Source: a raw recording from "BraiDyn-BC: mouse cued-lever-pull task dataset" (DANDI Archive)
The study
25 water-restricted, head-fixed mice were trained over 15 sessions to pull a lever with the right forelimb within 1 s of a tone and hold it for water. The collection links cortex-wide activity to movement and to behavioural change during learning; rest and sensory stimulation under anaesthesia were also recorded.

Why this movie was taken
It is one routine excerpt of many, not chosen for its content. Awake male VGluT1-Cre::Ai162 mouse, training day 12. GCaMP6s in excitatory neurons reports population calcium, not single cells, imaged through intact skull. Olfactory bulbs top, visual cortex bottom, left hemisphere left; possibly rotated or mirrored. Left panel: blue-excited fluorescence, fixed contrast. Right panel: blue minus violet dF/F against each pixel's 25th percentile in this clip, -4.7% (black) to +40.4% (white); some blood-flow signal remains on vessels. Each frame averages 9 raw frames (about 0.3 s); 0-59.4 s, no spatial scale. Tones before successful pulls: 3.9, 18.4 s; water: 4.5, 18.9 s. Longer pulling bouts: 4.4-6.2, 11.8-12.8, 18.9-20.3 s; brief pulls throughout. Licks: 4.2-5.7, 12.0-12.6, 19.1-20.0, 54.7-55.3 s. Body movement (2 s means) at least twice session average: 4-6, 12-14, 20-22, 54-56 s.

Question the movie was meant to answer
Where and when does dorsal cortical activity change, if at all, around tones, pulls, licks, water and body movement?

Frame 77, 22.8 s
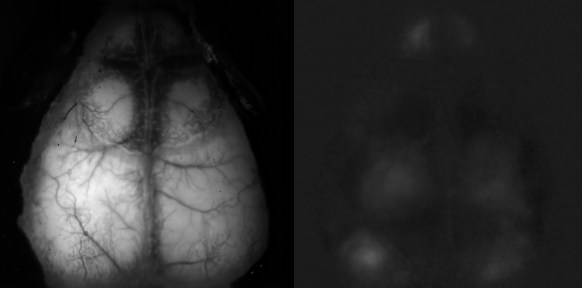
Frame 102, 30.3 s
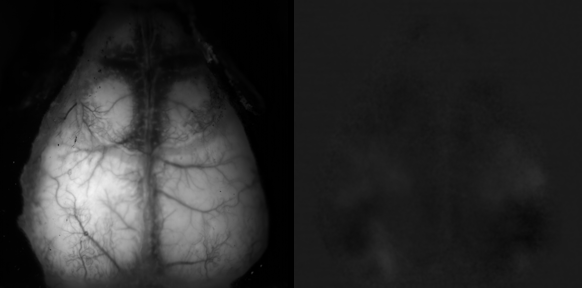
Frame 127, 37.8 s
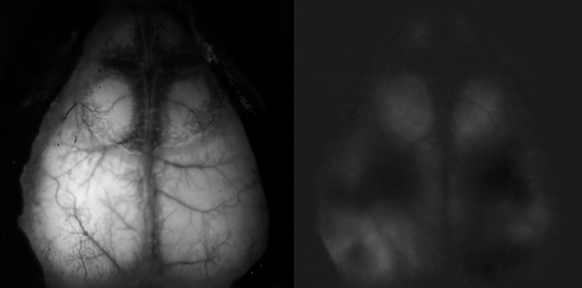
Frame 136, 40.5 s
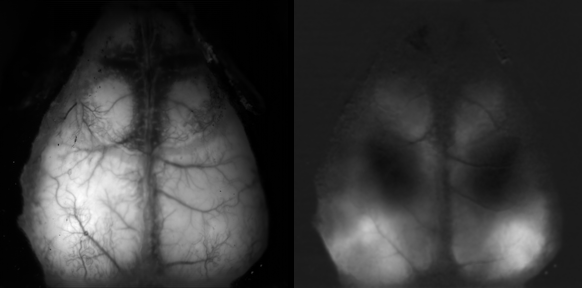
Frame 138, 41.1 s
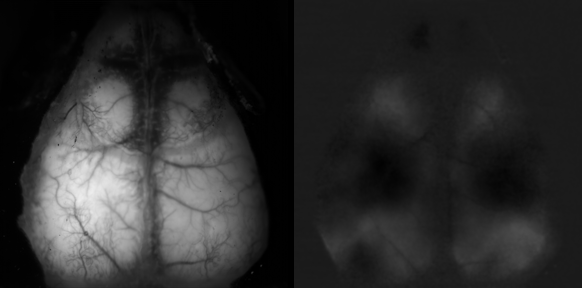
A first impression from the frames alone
The same brief pull has opposite somatosensory signatures in different cortical states. Seen: around the 23.7 s pull the left central focus is the strongest site. Around the pulls at 37.9 and 44.3 s frontal patches are raised on both sides while central somatosensory cortex is at or below reference. Inference: the lever may move in two cortical modes, one engaging limb somatosensory cortex and one frontal-posterior mode that suppresses or disengages it. The pulls may instead differ in limb use, force or posture.

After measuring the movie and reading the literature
Brief pulls raise limb cortex from different starting levels
Limb-sensing cortex looked bright at one brief lever pull and dark at two others, but it was already bright or dark before the mouse moved, and it brightened after all three pulls.

Not testable here: the first reader's decisive check needs paw kinematics across sessions, and only one-minute clips with 2 s load-sensor means were available. What follows concerns 13 brief pulls in one clip and 22 in four others.

The contrast seen is real in the pull-onset frames: left central cortex reads +8.7% at 23.7 s but -0.8% and -1.3% at 37.9 and 44.3 s, where left frontal is +5.6% and +5.1%. Opposite signatures do not follow, because a level is not a response. Before 23.7 s the central focus was already raised, on the tail of a long bout. Before the other two it was near or below its own clip reference. After all three it rose, by about 1.7, 4.6 and 6.3 points on the left. Against no-pull moments matched for starting level and trend, the excess was similar: 4.3, 5.5 and 4.9 points.

In the main movie central rose after 11 of 13 brief pulls and exceeded matched moments in 13 of 13. Elsewhere it rose after 18 of 22 and exceeded matched moments in 22 of 22, although two movies with one or two brief pulls fail their own test. Excess was unrelated to starting level in the main movie (rho 0.17) and weakly negative at rest in the same mouse (rho -0.49, p=0.06).

The frontal-posterior pattern also appears with no pull, at 34.2-34.5, 40.5 and 48.3 s. PMC10592480 describes bilateral anterior fluctuations in quiet rest; that these are the same is inference. Evidence against a simple reading: frontal rose strongly at 37.9 and 44.3 s but hardly at 23.7 s; a pull-free event lifts central by up to 3.7 points; two pulls show no net rise; and in the rest movie change maps are no more alike than raw maps.

Display processing contributes. The 25th-percentile reference makes slow drift look like suppression, and violet subtraction enlarges it by 1-3%; 0.3 s averaging blurs onset order; one minute holds few pulls. None makes the rise itself, which is present in uncorrected blue and on both sides. The cause, whether motor drive, feedback or arousal, is untested.

The source paper plots pull-aligned single-trial traces and reports less variability after onset (Fig. 7 caption and text). Additive ongoing and evoked activity is established for vision (PMC6510533), and slow limb-cortex fluctuations before pulls are published (PMC9671502). The finding is ordinary: a common pull-associated rise on a moving baseline.

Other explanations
1. Two lever modes with opposite somatosensory responses: about 2%. For: onset-frame maps anticorrelate. Against: central change is positive at all three named pulls, with similar excess.
2. Pre-pull state scales the response as an added component: about 20%. For: raw pre-versus-change rho -0.74 (main) and -0.84 (same mouse at rest); random times give -0.38 and -0.55 (p=0.11 and 0.03). Post-on-pre slope is flatter than at no-pull times in three other movies (p=0.045, 0.001, 0.012), two of which use mostly long pulls; main p=0.11. Against: after matching, excess versus starting level is rho 0.17 in the main movie and -0.49, p=0.06, at rest.
3. Differences in force, posture or accompanying movement: cannot be excluded or tested here; may explain the frontal differences.
4. Haemodynamic correction: about 5%. Implied violet drifts 1-3% and enlarges the level difference; blue alone shows the same low starts and rises.
5. A spontaneous frontal-posterior event overlapping the 37.9 and 44.3 s pulls: about 60%, compatible with the main explanation. By one threshold 2 of 11 pull onsets coincide with this pattern, and they are the two the reader chose. A pull-linked frontal response at just these two remains possible.

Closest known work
Nearest: PMC12307678 (opened in part): same dataset; pull-locked motor and somatosensory activity with less variability after onset. Differs: no sorting by prior state.
PMC6510533 (opened in part): widefield voltage and calcium in mice; ongoing bilateral activity adds to visual responses and explains up to 60% of single-trial variance. Same principle; differs in using visual stimuli, not self-made pulls.
PMC9671502 (opened in part): self-initiated lever pulls; single-trial limb cortex slow oscillations, preferred phases, variance falling before the pull in most mice. Differs: rewarded, locked-out pulls and decoding.
PMC10592480 (opened in part): quiet rest shows strong bilateral anterior-lateral frontal fluctuations, desynchronised from posterior cortex, without discernible movement. Resembles the pull-free frontal events; differs in using running mice. Identity not tested.
PMC3488699 (opened in part): linear summation of ongoing and evoked haemodynamics in anaesthetised rodents; analogy only.
Left as new: only that the additive picture fits 13 brief uncued pulls in one clip.

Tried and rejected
Opposite-sign central response: rejected in 12 ROI settings and against matched no-pull moments (13/13 above). Frontal rise as a consistent pull signature: not above random times in the main movie (p=0.23) or the same mouse at rest (p=0.14), though the same test detects it in three other mice (p<=0.0007), mostly with longer pulls. A mode index predicting central change (rho 0.75) was set aside: it contains minus the pre-pull level. In the same-mouse rest movie change maps were no more alike than onset maps (0.17 v 0.19), which goes against a stereotyped pull map. My first count pooled long bouts (34 of 37 in other movies); replaced by brief pulls only. Matched p values are optimistic: few controls, reused between pulls, and a poor match at 54.9 s, inside a large active period. Duplicated frames, motion and saturation rejected as causes.

